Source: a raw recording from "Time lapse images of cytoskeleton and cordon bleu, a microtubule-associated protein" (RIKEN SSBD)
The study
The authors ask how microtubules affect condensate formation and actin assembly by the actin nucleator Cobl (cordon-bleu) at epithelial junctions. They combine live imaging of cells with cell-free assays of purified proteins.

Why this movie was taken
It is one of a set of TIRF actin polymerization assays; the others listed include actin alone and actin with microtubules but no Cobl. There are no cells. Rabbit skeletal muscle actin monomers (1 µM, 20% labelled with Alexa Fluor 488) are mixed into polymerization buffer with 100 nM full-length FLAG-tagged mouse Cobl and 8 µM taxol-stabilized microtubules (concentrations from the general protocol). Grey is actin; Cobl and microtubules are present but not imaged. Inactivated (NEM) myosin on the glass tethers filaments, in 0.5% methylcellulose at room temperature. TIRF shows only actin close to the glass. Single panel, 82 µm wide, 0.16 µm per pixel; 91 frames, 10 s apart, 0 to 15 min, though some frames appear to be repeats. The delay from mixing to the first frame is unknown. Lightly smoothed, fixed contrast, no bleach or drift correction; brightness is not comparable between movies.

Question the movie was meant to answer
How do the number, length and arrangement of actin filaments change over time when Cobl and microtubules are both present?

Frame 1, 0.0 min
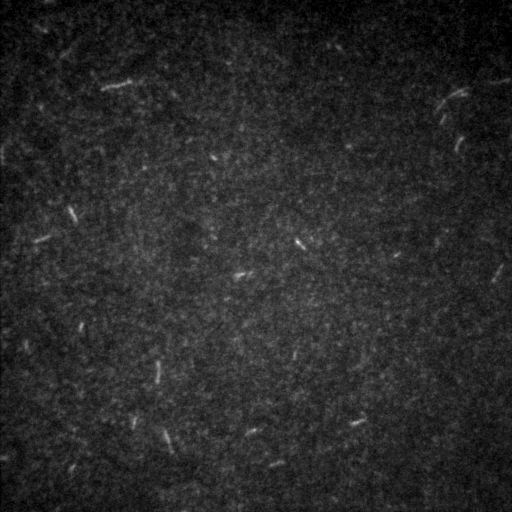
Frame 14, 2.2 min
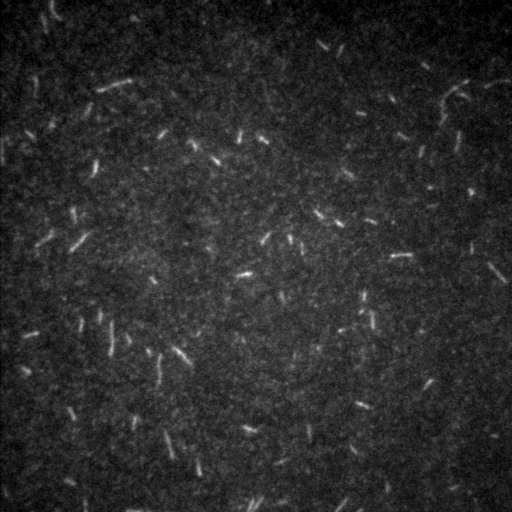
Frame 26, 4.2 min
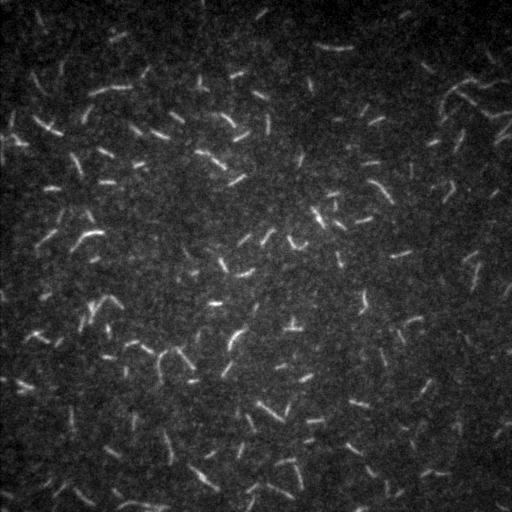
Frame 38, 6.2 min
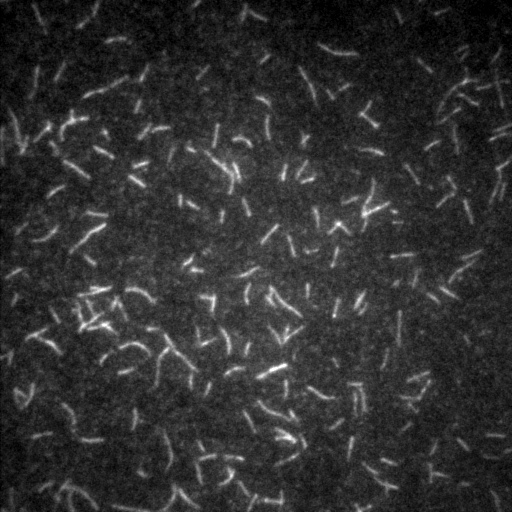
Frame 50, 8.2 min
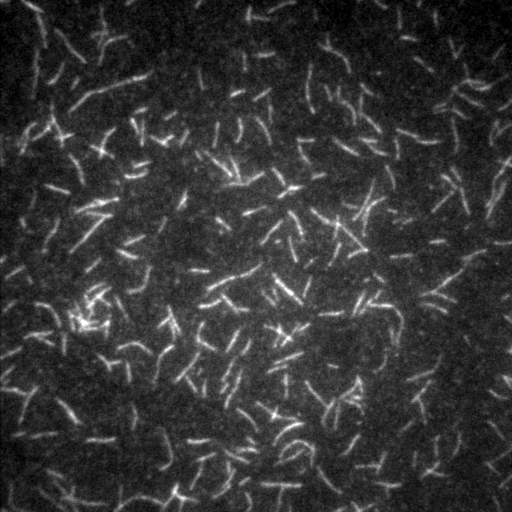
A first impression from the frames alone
New filaments are too long for the growth rate seen on the glass, so most probably formed elsewhere. Filaments usually first appear already about 1.5-4 µm long between frames a few tens of seconds apart, and few are seen to emerge from a dot and lengthen. Anchored filaments here gain only about 0.3 µm per minute (notes), so a 3 µm filament would need about 10 min at that rate. Either the mixing delay was long, or filaments grow faster in solution than when tethered, or solution filaments lengthen by annealing. The rising count would then mainly report capture of material made out of view, so a Cobl effect on surface number could reflect nucleation in solution or on unseen microtubules.

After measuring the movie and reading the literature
Actin filaments land on glass ready-made
In this cell-free test, 31 of 34 well-separated early filaments appeared on the glass within one frame, typically already 1 to 2 µm long, so they very probably formed out of view and were then caught.

Limits first: the tests that would settle the mechanism (recorded mixing delay, bulk samples, varied myosin density) cannot be run, and the source paper could not be opened.

The first reader said that new filaments arrive too long for the growth seen on the glass, and so formed elsewhere. The abrupt arrival is real in this movie. The lengths were overstated, and the reasons offered for them are untested.

I removed 23 repeated frames, calibrated detection with injected filaments and followed isolated newcomers. In frames 1-21 there were 34, median first length 1.6 µm, none at 3 µm. One frame earlier, 31 of 34 places held no comparable spot, even allowing for pivoting; 19 of these were at least 1.5 µm long. Simulated filaments growing from a dot while pivoting were abrupt in 4 of 65 cases and never both long and abrupt. The gallery shows blank fields followed by a pivoting rod. Another 38 newcomers lay close to other filaments and remain untested.

Could the processing make this? The light smoothing and fixed contrast cannot, since simulated growth put through the same frames and analysis does not produce it. Dropped frames could, but the repeats look inserted, and other movies without repeats also show long abrupt arrivals. Imaging only the layer near the glass is what hides the earlier history.

Glass growth is slow, median 0.34 µm/min, and 0.25 with actin alone, against published 1.5-2 µm/min in related conditions (conversion mine). The gap is unexplained; less active actin or a wrong clock would do it. At this rate a typical newcomer is 4-5 min old, not 10. Arrival length rises 0.07-0.26 µm/min, giving no clear need for faster growth in solution, though microtubules-only movie 2 leaves room for it. The main movie also starts with 34 filaments against 9 and 10 in its replicates, so a longer delay or quicker start is likely.

The pattern is not uniform. Early abrupt arrivals were 11 of 15 and 15 of 41 in the Cobl replicates, 4 of 12 in actin alone and 1 of 7 in microtubules-only 2. Long abrupt arrivals appear in all four over frames 1-61, so neither Cobl nor microtubules are needed.

For this movie, then, the early count on glass reports formation out of view combined with capture. A Cobl effect on surface number need not mean nucleation at the glass, but may still reflect real nucleation. Capture from solution is expected in this kind of assay; I found no paper that plots first-appearance length.

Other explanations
1. Growth from dots on the glass: fails for 31 of 34 here; fits 3 of 34, and may be the main early route in Cobl+MT 1, ctrl1 and MT 2, though some of those spots are at noise level. Probability as main route in this movie 0.04.
2. Faster growth in solution: MT 2 slopes leave room for it; main-movie slope 0.11 does not require it. A published comparison finds NEM-myosin does not slow the barbed end (11 against 9.7 per µM per s). Needs the mixing delay or bulk samples; cannot be run. Probability 0.2.
3. End-to-end annealing: not testable here; should be slow at early, low filament numbers (inference). Probability as main cause of length 0.1.
4. Longer mixing delay or quicker start in this replicate: main has 34 objects at least 1 µm at frame 1 against 9 and 10; the replicates reach about 35 at 1.7 and about 2.7 min. Explains the head start, not the landing. The delay is not recorded. Probability that it contributes 0.7.
5. Filaments already anchored nearby moving in: objects within 8 px over three frames were excluded and pivoting was tested; larger jumps were not. Probability that this is over 20% of arrivals 0.1.
6. Unseen microtubules as birthplace: not imaged; unnecessary, since landing occurs in actin alone.

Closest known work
Nearest opened: PMC4375888 (Side-binding proteins modulate actin filament dynamics, eLife 2015), passages read. Same: TIRF of filaments on NEM-myosin. Different: measures elongation and pausing; barbed-end k_on 11 per µM per s, about 1.5 µm/min at 1 µM (conversion mine); rates here are several times lower, even with actin alone (0.25). No landing reported in passages read.
PMC10216264 (solution crowding, Biomolecules 2023), passages read. Same: 1 µM actin, 20% Alexa label, room temperature, TIRF. Different: biotin tethers; 35.9 nm/s (2.15 µm/min); filaments seen from submicron length.
PMC4559358 (Cobl and calmodulin, PLoS Biol 2015), passages read: Cobl background; no match for TIRF.
Left as new: only the measured first-appearance lengths and abruptness in this assay; capture from solution itself is expected from general knowledge.

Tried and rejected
A low ridge threshold outlined noise; a calibrated one replaced it. Centroid tracking gave few growth tracks (23 in main); mask-overlap tracking gave 77. C+MT1 growth (0.07 µm/min, 23 tracks) is much lower than the others and is probably pulled down by dim dots (inference). A first run of the pivoting test returned no output; a shortened run succeeded. Clusters and crossings were left out. Capture probably favours longer filaments, so first lengths are not the solution distribution.

